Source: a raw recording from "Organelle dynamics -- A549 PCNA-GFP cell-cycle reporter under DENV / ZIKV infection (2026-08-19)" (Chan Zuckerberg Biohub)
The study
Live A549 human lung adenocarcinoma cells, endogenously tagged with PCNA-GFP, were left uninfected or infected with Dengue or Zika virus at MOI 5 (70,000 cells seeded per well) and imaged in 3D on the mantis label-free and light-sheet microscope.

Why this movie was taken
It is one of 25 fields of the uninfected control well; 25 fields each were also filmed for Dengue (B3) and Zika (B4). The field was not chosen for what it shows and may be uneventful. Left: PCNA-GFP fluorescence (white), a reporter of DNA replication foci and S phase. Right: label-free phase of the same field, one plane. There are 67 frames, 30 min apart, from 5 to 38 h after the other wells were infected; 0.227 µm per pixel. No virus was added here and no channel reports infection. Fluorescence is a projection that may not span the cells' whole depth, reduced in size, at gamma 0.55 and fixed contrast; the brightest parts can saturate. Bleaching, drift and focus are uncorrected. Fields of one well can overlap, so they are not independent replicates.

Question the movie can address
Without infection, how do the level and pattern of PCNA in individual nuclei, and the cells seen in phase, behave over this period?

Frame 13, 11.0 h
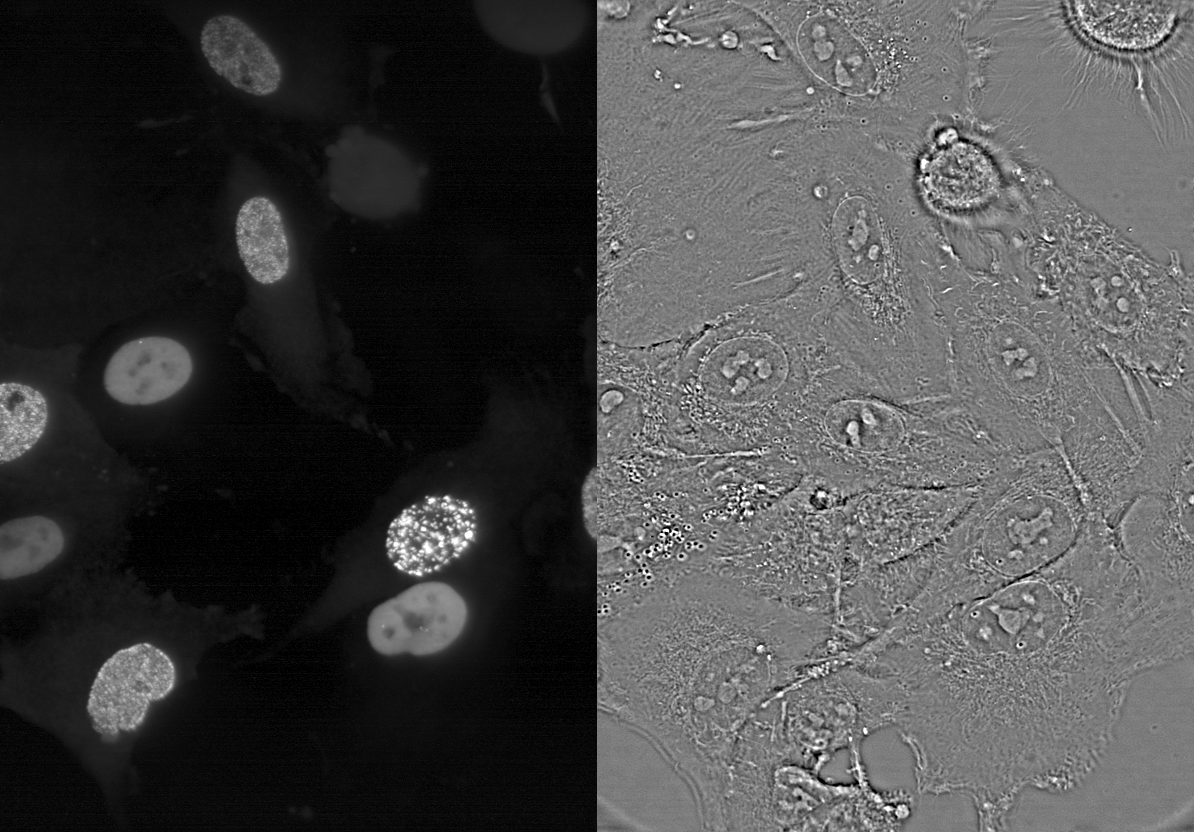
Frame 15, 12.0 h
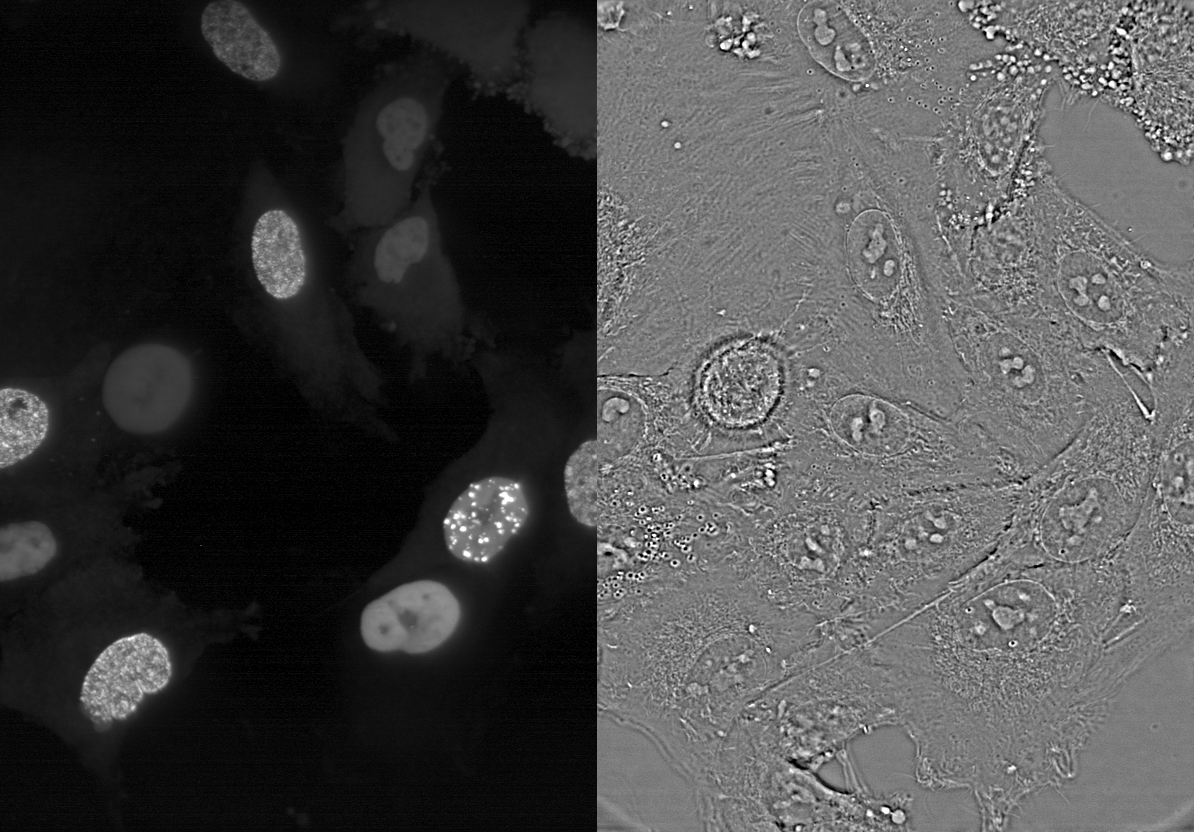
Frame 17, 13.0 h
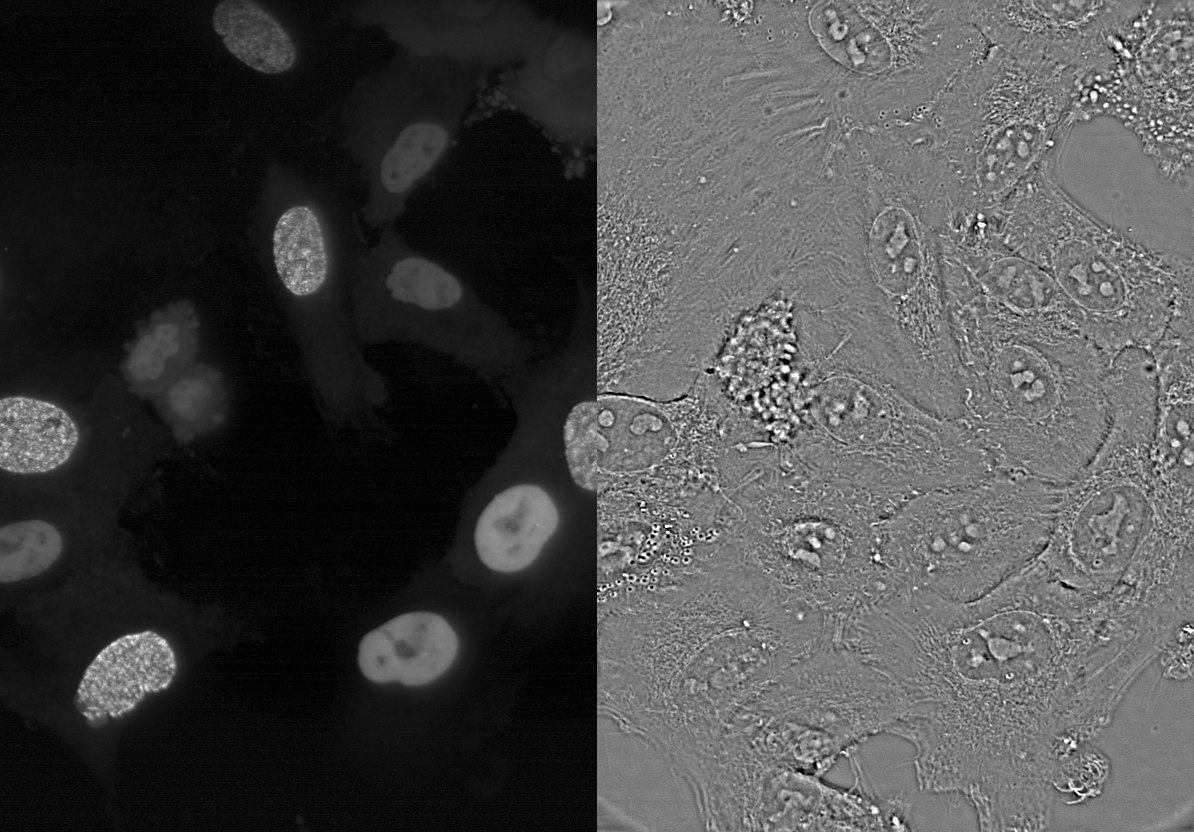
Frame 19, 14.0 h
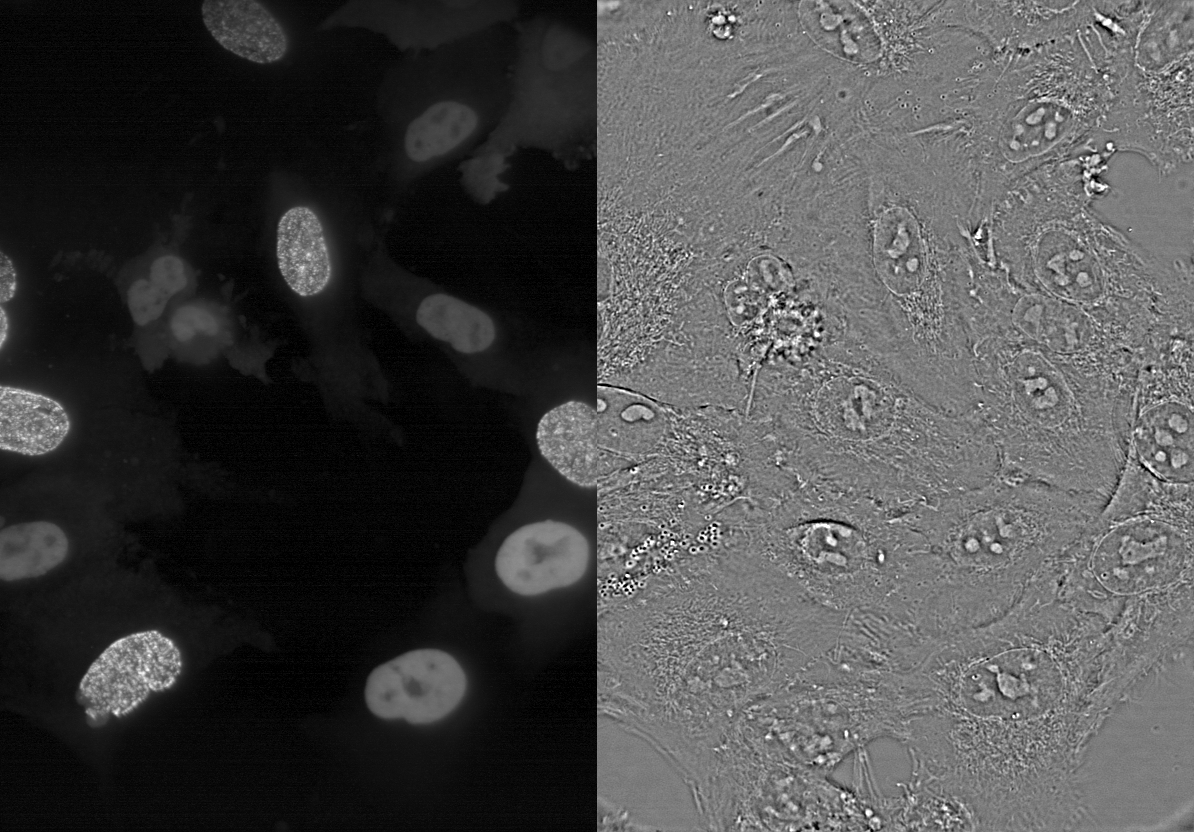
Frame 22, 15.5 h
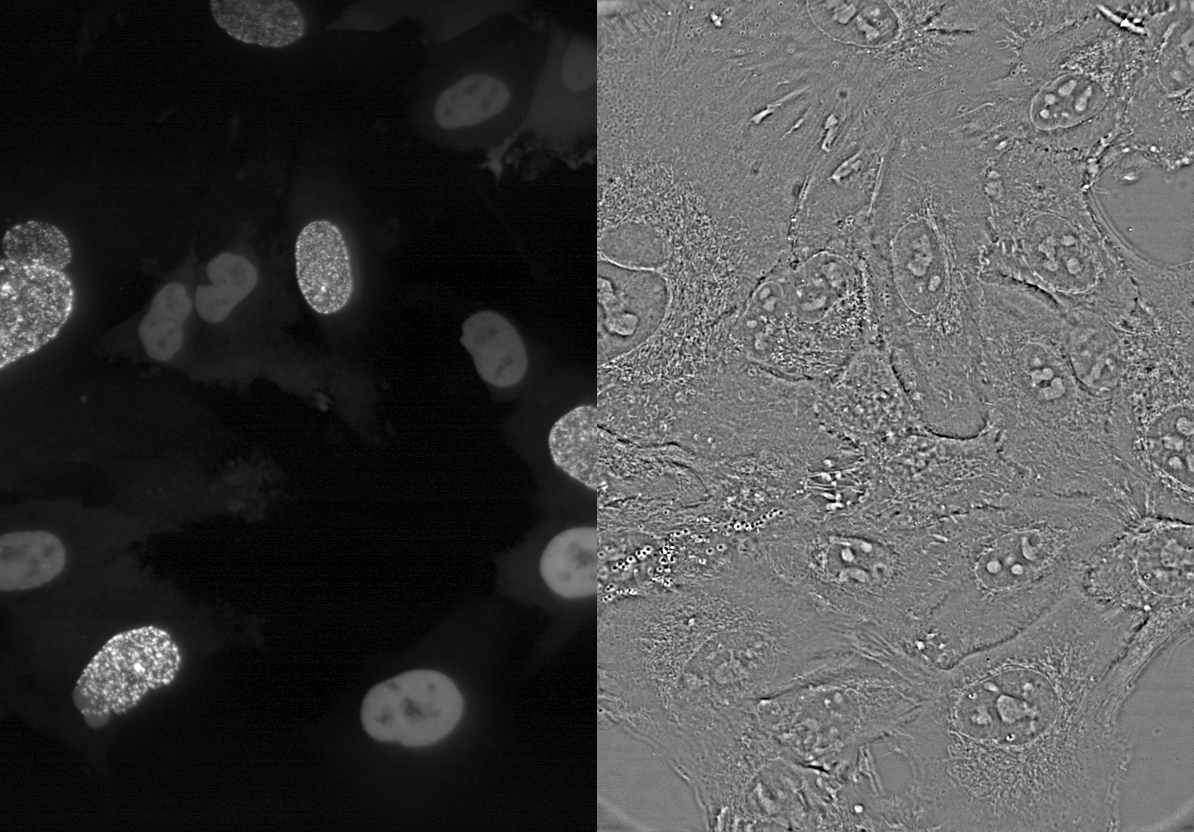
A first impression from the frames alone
PCNA-GFP-positive daughters may bleb longer after mitosis than daughters without detectable PCNA. Seen: several PCNA-positive cells become compact balls whose daughters bleb for an hour or more (divisions near 12.5 and 23 h). Several cells without detectable PCNA divide as flatter polygons, dumbbells or spindles (10.5, 15.0, 21.0, 33.0, 38.0 h), and their daughters flatten quickly. At 22.5 h two neighbours of different type enter mitosis together: the PCNA-negative pair is flat by about 24 h, while the positive pair still blebs at 25.5 h. Exceptions exist, including negative cells that round or bleb near 9 and 37 h and positive daughters that flatten fast. Inference: distinct subclones, local crowding, or greater light sensitivity of GFP-bearing cells could differ in cortical contractility. Any such difference matters when this well is used as a virus-free baseline.

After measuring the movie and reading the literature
Glowing PCNA cells bubble more after dividing
In five views of one virus-free culture of tagged lung cancer cells, daughters of 30 of 33 divisions with visible PCNA-GFP bubbled at their surface for at least half an hour, against 4 of 23 divisions without visible tag, for reasons not yet tested.

Not tested: cause, genotype, reduced light, infected wells. Visual scores were marked on phase-only sheets but finalised after fluorescence numbers had appeared, and randomised rescoring could not be done. One well was sampled.

Dividing cells round up, split and respread; blebs appear when the contractile cortex is tense or loosely attached. The first reader suggested that PCNA-GFP-positive daughters bleb longer than daughters without visible tag.

The focal comparison is real. Two neighbours are in mitosis together at 22.5 h. The untagged pair is flat within 1-1.5 h; both tagged daughters are still blebbing in phase and fluorescence at 25.5 h, one to about 30 h. That is one exceptional pair.

I listed 58 divisions in five uninfected fields and measured GFP. Blebbing for at least one further frame occurs in 30 of 33 positive and 4 of 23 negative divisions; for at least an hour in 18/33 and 2/23. The direction is the same in all five fields, although one has a single negative and one is not significant alone (4/5 vs 2/7). An observer-free phase texture agrees at cytokinesis and 30 min later (p=0.005, 0.002), but its separation is moderate (AUC 0.72-0.74). The difference vanishes at 1 h, and later texture and spot counts are higher in the NEGATIVE group (for example p=0.002 at C+4). These scores also respond to granules and edges. So the safe claim is a difference in the first half hour to hour; longer durations rest on visual scoring.

Negatives sit in denser surroundings, a true confounder. The difference nevertheless persists in all texture terciles (one at p=0.10) and in matched pairs: positive longer in 13, negative in none, three ties.

Why is inference. The likeliest account is a mixed culture of tagged and untagged sublines differing in cortical tension or adhesion. GFP-sensitised light damage is disfavoured, because visual duration is unrelated to GFP level or imaging time among positives, but is not excluded. Two long-blebbing 'negatives' may be dim positives, a post hoc point. Phase is one plane, so taller cells may simply show more blebs; tagged cells do have higher texture before division.

The record has no paper and is silent on this. The nearest paper opened, on Ras and respreading, reports faster respreading and no tagged/untagged comparison (PMC7614879). What is left as new is the association within one culture. Its practical meaning is modest: visible tag status should be recorded when blebbing or rounding is scored in this uninfected well. Genotyping, PCNA staining and a blind low-light repeat would decide it.

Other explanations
1) GFP-sensitised light damage, about 15%; decisive test (reduced light or phase only) cannot be run here. For: light can cause blebbing (PMC10620154). Against: no dependence of visual duration on GFP level or imaging time among positives; the two dimmest possible positives bleb 3-4 frames. Not excluded.
2) Crowding or position as the main cause, about 12%. For: negatives sit in more textured surroundings (23.2 vs 19.6, p=0.02) with less empty area (7% vs 14%, p=0.005). Against: the difference persists in every texture tercile (14/15 vs 2/4, p=0.10; 11/12 vs 1/8; 5/6 vs 1/11), in both halves of empty area (8/10 vs 2/17; 22/23 vs 2/6) and in matched pairs. Texture is only a proxy for density.
3) Scoring bias or 30-min sampling exaggerating the split, about 15%. For: not formally blind; AUC only 0.74. Against: observer-free texture agrees at C and C+1, also within movies (p=0.002, 0.005).
4) The PCNA tag or its clone selection altering the cells, about 5%; no test possible here.
5) Focus or projection making tagged cells look untagged, about 3%: negatives are near background in almost every frame from C-4 to C+4; the few rises fit neighbours.

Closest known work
Nearest opened: PMC7614879 (passages by find-words): oncogenic HRas-V12 in MCF10A alters mitotic rounding and post-mitotic respreading through actomyosin contractility. Same: a genetic difference changes respreading. Differs: respreading is FASTER with Ras; no tagged/untagged mixture; prolonged daughter blebbing not found in the passages read. Left as new: the within-culture association of visible PCNA-GFP with early daughter blebbing.
PMC10620154 (opened by find-words): light prolongs mitosis; mentions membrane blebbing as a general effect of severe oxidation. No tagged/untagged comparison in the passages read.
PMC8718804 (opened by find-words): blue light and PC3 motility; mitotic delay insensitive; calls blebbing an insensitive readout.
Not opened (abstract only): PMC3763371 (Ect2/RhoA and mitotic rounding); PMC12346671 (knock-in pools and clonal variability); PMC4769141 (actin-GFP and mechanics).

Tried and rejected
Thresholded local-SD segmentation of mitotic cells: too noisy from debris and granules. Randomised crop rescoring: no pictures returned. GFP dose and imaging time as drivers: no trend in visual duration; of the 14 automatic dose correlations only the spot count at C+4 passes 0.05, and it is negative (rho -0.39, p=0.03). Edge effects: removing them leaves the result. Crowding: stratified and matched, result stays. A check was a script error, redone as a check. Repeated or spliced frames: none indicated; saturation about 0.1% of fluorescence pixels at most. Overlap of the main field with field 0077: division times and places did not match by eye, no registration done; overlap among the others not tested. 

Could the rendering have produced it? Blebbing was scored in phase, a single plane, so blebs above or below that plane are missed; a taller, rounder cell may show more of them. Gamma and fixed contrast could hide a very dim tag (two negatives may be such), but cannot create phase blebs. Projection does not explain the phase difference.

